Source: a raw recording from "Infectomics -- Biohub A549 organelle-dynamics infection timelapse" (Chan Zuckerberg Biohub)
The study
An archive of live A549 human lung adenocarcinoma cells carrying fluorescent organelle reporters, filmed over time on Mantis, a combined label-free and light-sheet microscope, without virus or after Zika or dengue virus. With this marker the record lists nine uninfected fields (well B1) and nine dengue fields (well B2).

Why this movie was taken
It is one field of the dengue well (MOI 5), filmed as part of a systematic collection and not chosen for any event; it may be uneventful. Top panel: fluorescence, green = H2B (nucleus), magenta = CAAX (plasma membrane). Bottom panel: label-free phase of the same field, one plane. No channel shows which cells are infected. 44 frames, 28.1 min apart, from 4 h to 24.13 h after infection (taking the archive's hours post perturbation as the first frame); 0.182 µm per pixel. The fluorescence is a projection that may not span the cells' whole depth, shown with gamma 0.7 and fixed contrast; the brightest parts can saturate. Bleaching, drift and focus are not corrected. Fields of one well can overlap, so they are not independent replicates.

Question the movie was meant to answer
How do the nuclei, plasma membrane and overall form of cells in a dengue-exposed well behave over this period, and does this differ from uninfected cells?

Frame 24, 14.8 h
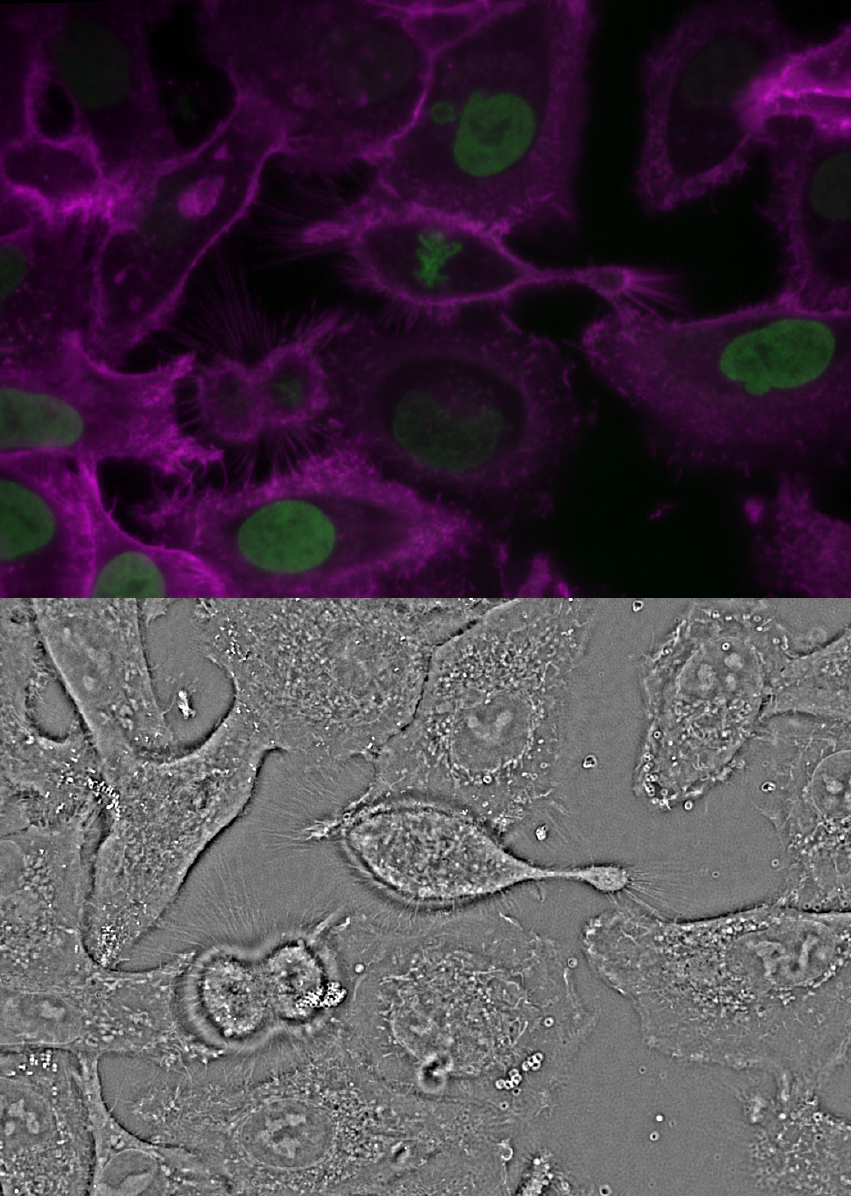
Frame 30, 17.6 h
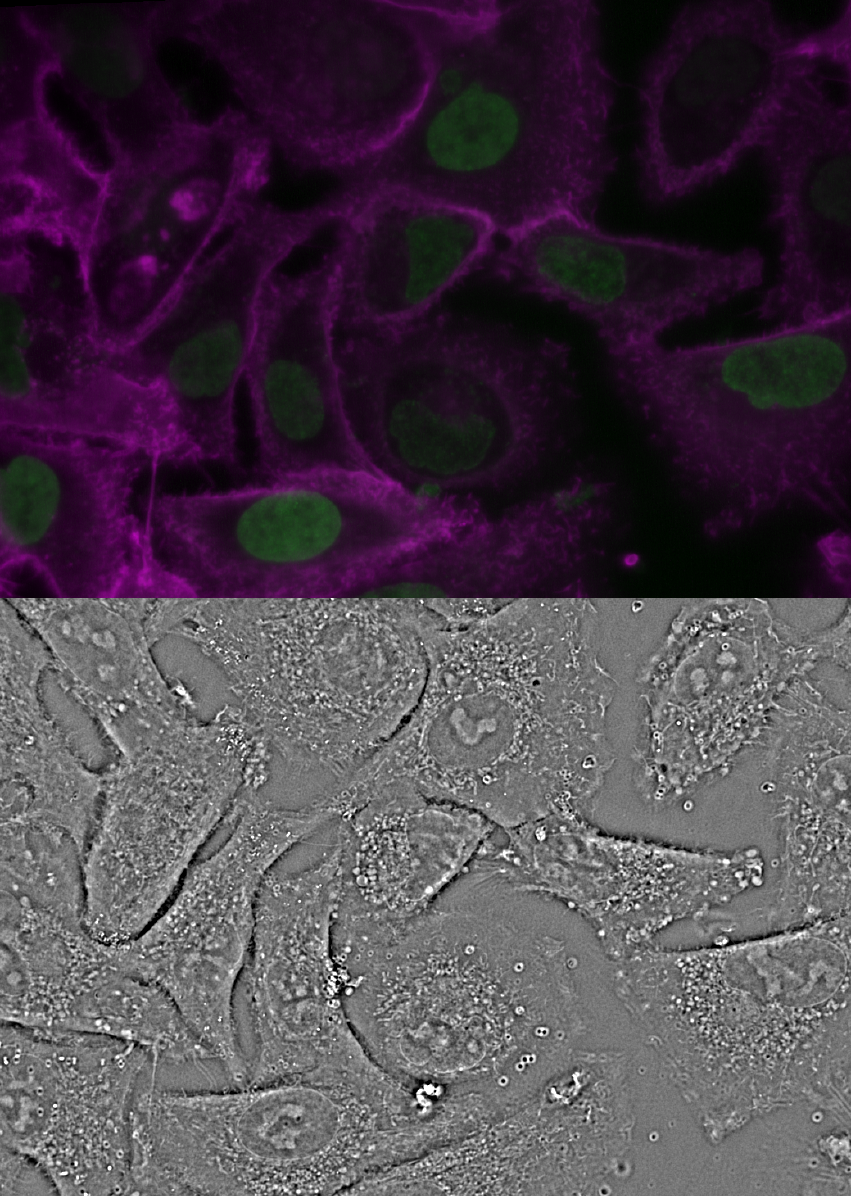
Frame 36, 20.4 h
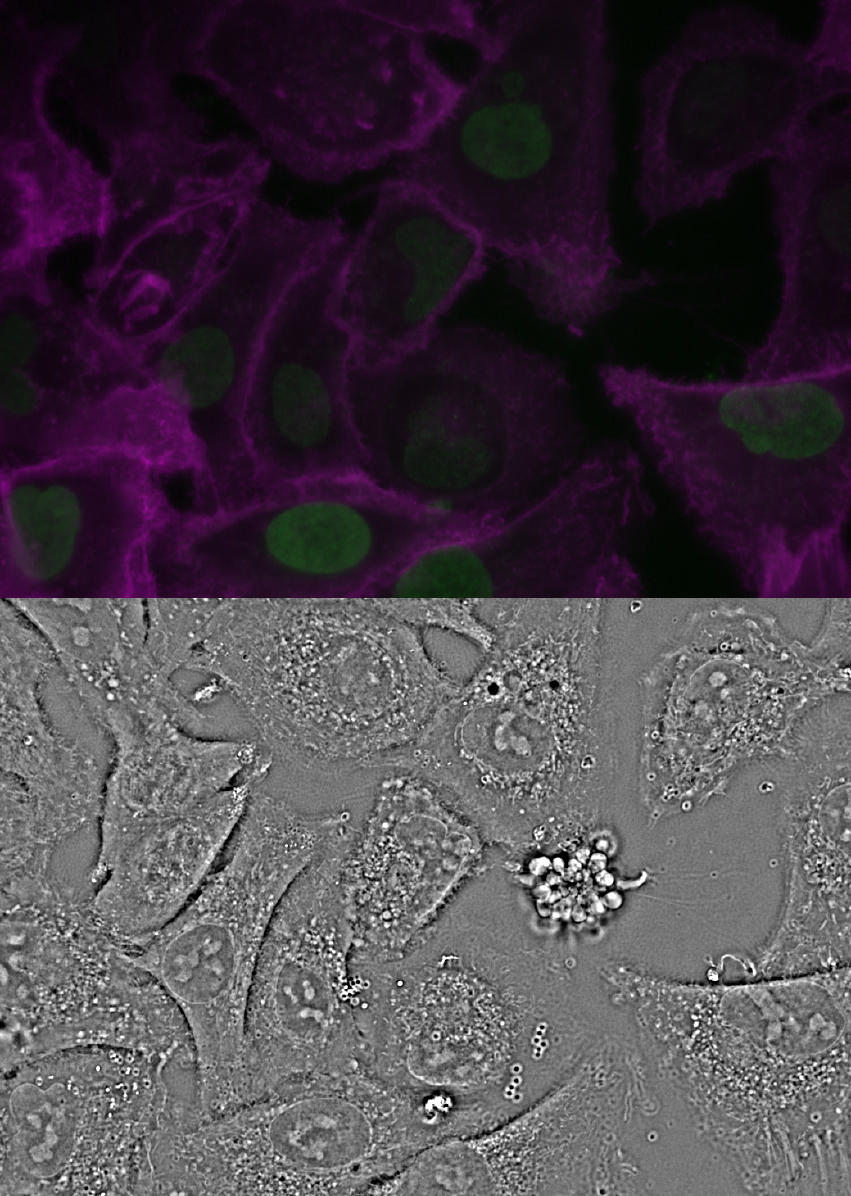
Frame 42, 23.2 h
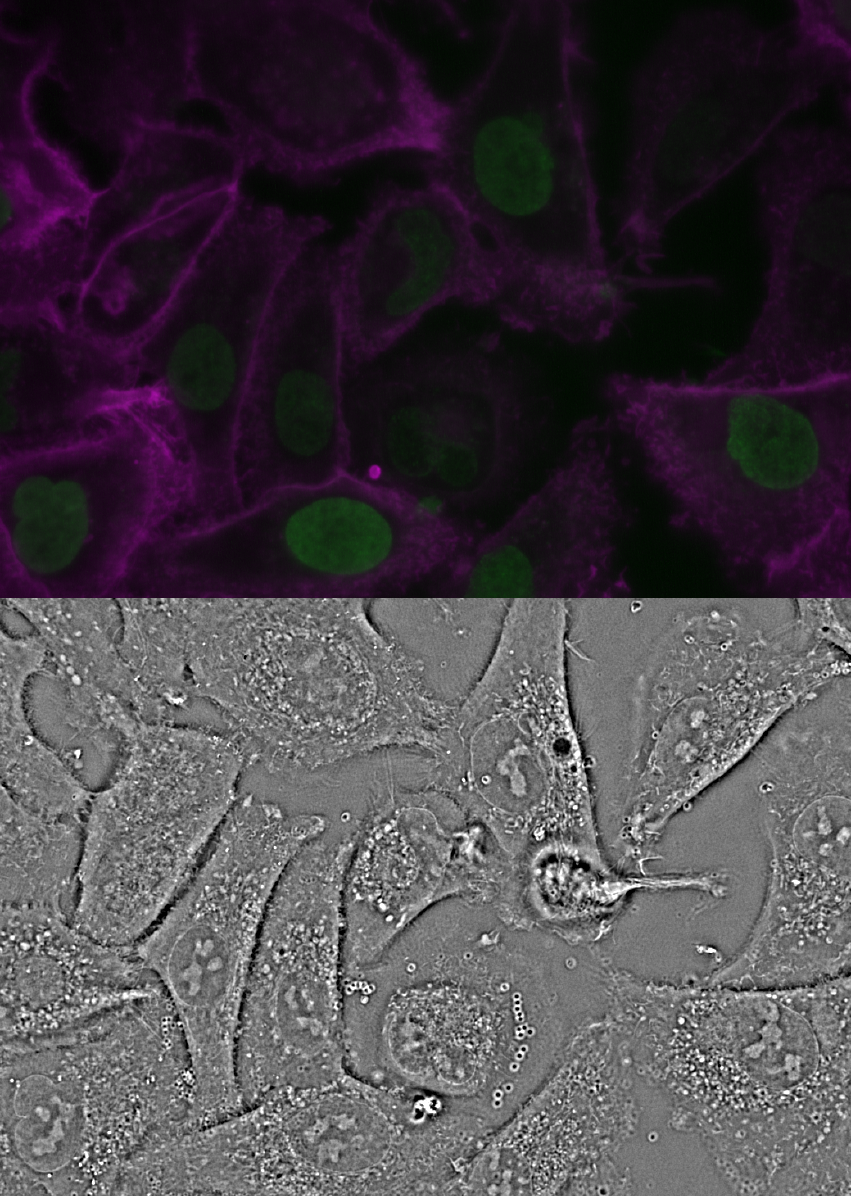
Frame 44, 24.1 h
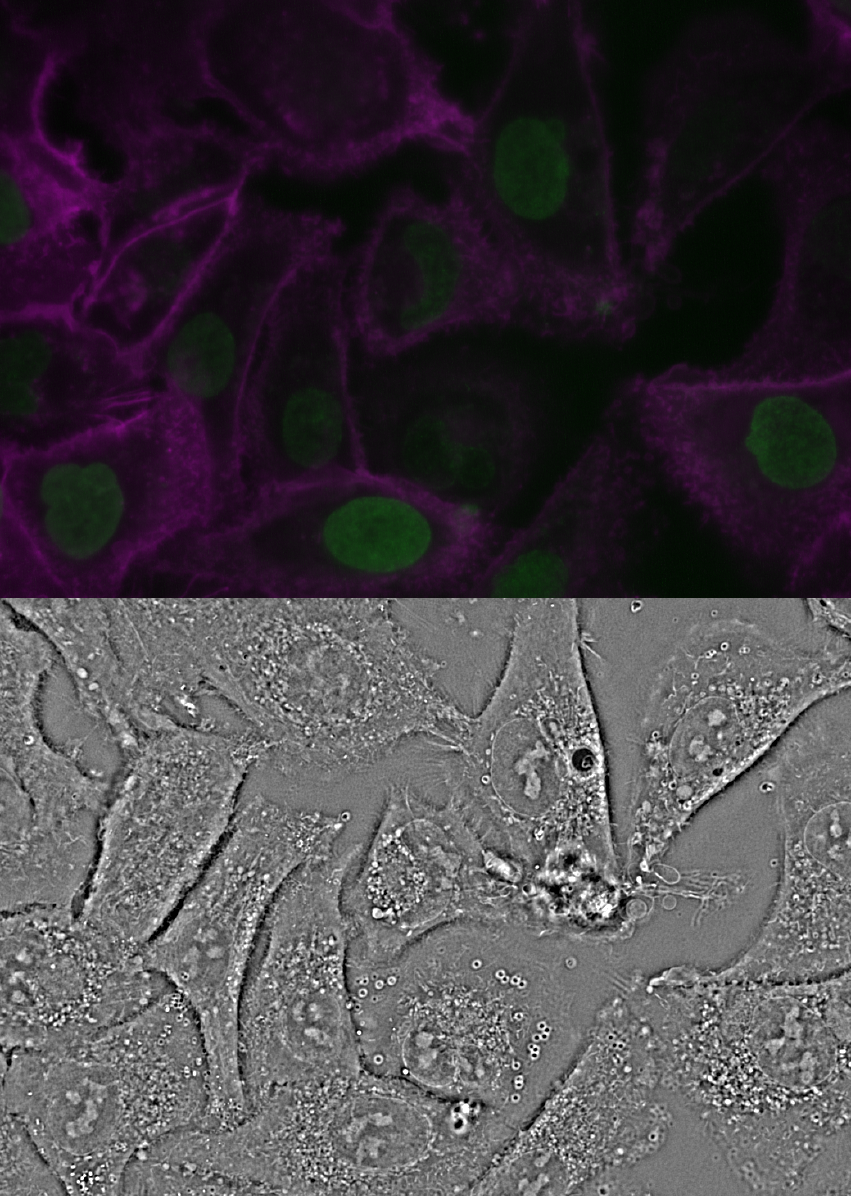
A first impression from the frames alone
A concentric 'fried-egg' state: crescent nucleus inside a sharply bounded, granule-packed disc. Seen: from about 12.9 h the round nucleus turns crescent-like or two-lobed. A circular CAAX-poor zone bounded by a rim surrounds it, and phase shows a compact granular disc within a thin, nearly featureless lamella. The state lasts about 11 h without collapse or division. Known: flaviviruses build perinuclear ER factories, and Zika can reorganise the cytoskeleton around them, but granule crowding also rises in uninfected fields. Inference: organelles, perhaps confined by a filament cage, may indent the nucleus. The sharp circular boundary is more specific than general granularity and may be a better candidate phenotype.

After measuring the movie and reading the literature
Dented nucleus in a dark zone: uninfected too
In one cell of the dengue-exposed well a nucleus that was already notched becomes more deeply dented inside a rimmed zone poor in membrane marker, but 2 of 35 scored uninfected nuclei (in one of three fields) show that same pairing, so the pairing cannot by itself mark infection.

The test that matters most could not be run: no channel shows whether this cell is infected, and no ER, centrosome or filament marker exists. What follows concerns architecture, not cause.

The cell is real and changes slowly. In frame 1 (4 h) the nucleus is already notched, with small puncta in the notch, where the centrosome and Golgi would be expected (inference). A CAAX-poor zone with a brighter surround is also present at 4 h and does not gain contrast later. The notch then deepens at about 12-13 h, as the reader saw: median solidity 0.962 in frames 1-12 and 0.893 in frames 20-36. Degrading early frames to late brightness does not reproduce this, and neither of two neighbouring nuclei follows it. In phase the lamella smooths and the centre becomes more granular. Contraction of the disc was not shown, and the last frames are too dim for outlines.

Crescent nucleus plus rimmed zone is not restricted to the dengue well. Two adjacent cells in uninfected field B_1_002001 show it plainly. In shuffled crops from one frame, the strict pairing was scored in 2 of 35 uninfected and 1 of 27 dengue-well nuclei, and the rimmed zone alone in 9 of 35 and 2 of 27, in all three control fields. The numbers are small, the scorer had seen the movies and there is one well per condition, so no rate difference is claimed. They do show that the circular boundary cannot by itself identify infection.

One part goes against a fully ordinary account. The complete triad, with a smooth lamella around a compact disc, was matched in none of the 35 control nuclei. A phase-confinement ratio places this cell fourth of 61, and the top seven are all in the dengue well. That measure favours sparse, flat cells, density was not controlled and its repeat failed. The contrast is unresolved.

Projection may have produced part of this. If the plasma membrane over the thick perinuclear region lies outside the projected depth, a dark zone with a rim follows; that is untested without z-stacks. Phase is one plane whose sharpness drifts up slightly.

I favour, at about 75%, a pericentrosomal organelle mass indenting the nucleus in thick endoplasm. The nearest paper opened, PMC11647624, shows vimentin at nuclear concavities and vimentin-dependent dysmorphia in A549 without virus. Only a live view of the pairing is left as new. A caged replication compartment remains possible: flaviviruses concentrate ER perinuclearly from 16 hpi, and WNV and ZIKV build caged one-sided clusters in A549 by 24 hpi. Neither the record nor a search supplied a source paper.

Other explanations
(1) Flavivirus replication compartment or aggresome-like mass in a filament cage, for the late deepening and centralisation. For: perinuclear ER concentration rises from 16 hpi, DENV stated to be similar; WNV and ZIKV form one-sided, vimentin-caged clusters in A549 by 24 hpi; the confinement ranking favours the dengue well. Against: notch and zone exist at 4 h; that pairing occurs uninfected. Untested: infection of this cell, any cage. About 13%.
(2) Light stress or senescence-like retraction as main cause, included in the 75%: heavy bleaching (approximately linearised H2B 2189 in frame 1 to 44 in frame 38; frame 1 may saturate). Not separable; no unilluminated control.
(3) Display, projection or focus. Bleaching rejected for the notch in frames 20-36. Projection could well create or exaggerate the CAAX-poor zone and its rim, and changing depth could alter its apparent sharpness; without z-stacks this is untested. Phase is one plane; its global sharpness, 11.4-13.5, is roughly stable but drifts upward, so part of the rise in granularity inside the disc may be focus. About 12% that this accounts for most of the apparent zone and granularity change.

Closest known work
Nearest, PMC11647624 (opened, passages): vimentin accumulates at the concavity of dysmorphic nuclei in MDA-MB-231; TGFbeta-induced dysmorphia in A549 needs vimentin. Same: indented nucleus, accumulation at the dent, A549, no virus. Differs: fixed, stained; no rimmed zone in the passages read. Left as new: only a live view of the pairing with a CAAX-poor zone, itself perhaps a projection effect.
PMC13288479 (opened, passages): WNV and ZIKV one-sided replication clusters in vimentin and microtubule cages in A549 by 24 hpi. Differs: viruses and markers; no nuclear indentation or dengue result in passages read.
PMC10754076 (opened, passages): ZIKV concentrates ER in perinuclear compartments; DENV stated similar. Differs: ER and viral markers; no crescent in passages read.
PMC12968617 (opened, passages): DENV-2 compacts vimentin near the nucleus, U2OS, 48 hpi. Differs: cell, time, stain.
PMC10766649 (opened, passages): ZIKV draws actin, tubulin and vimentin perinuclearly, SUN2-dependent. No crescent in passages read.
PMC3447744 (abstract in search only, not opened): HCMV kidney-shaped nucleus round an assembly compartment; another virus.

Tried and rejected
Measurements against my reading: (a) phase-confinement ratio in frame 32: target 3.04, fourth of 61; ranks 1-7 all lie in the dengue well (five in the main field, two in B_2_002001); highest uninfected 2.42, median 1.51. Ranks 1 and 2 show no disc on the crops, and the ratio favours sparse, flat cells, but density was not controlled; repeating it over more frames failed (a check error; a check returned nothing), so this contrast is unresolved. (b) The full triad was not matched in any control crop. (c) Crescent or clear notch, loosely scored: 4/35 uninfected, 3/27 dengue, so no excess in controls. (d) Low-solidity fractions in late frames were 0.17, 0.36, 0.32 uninfected and 0.32, 0.14, 0.20 dengue, but hollow outlines of bleached nuclei bias this and it was dropped.
Scoring: 71 shuffled, label-hidden crops of frame 32, 9 removed as unusable; I had already viewed the movies, so not truly blind. Fields of a well can overlap and there is one well per condition, so no significance test was made. Polar radius was too noisy for a contraction claim.

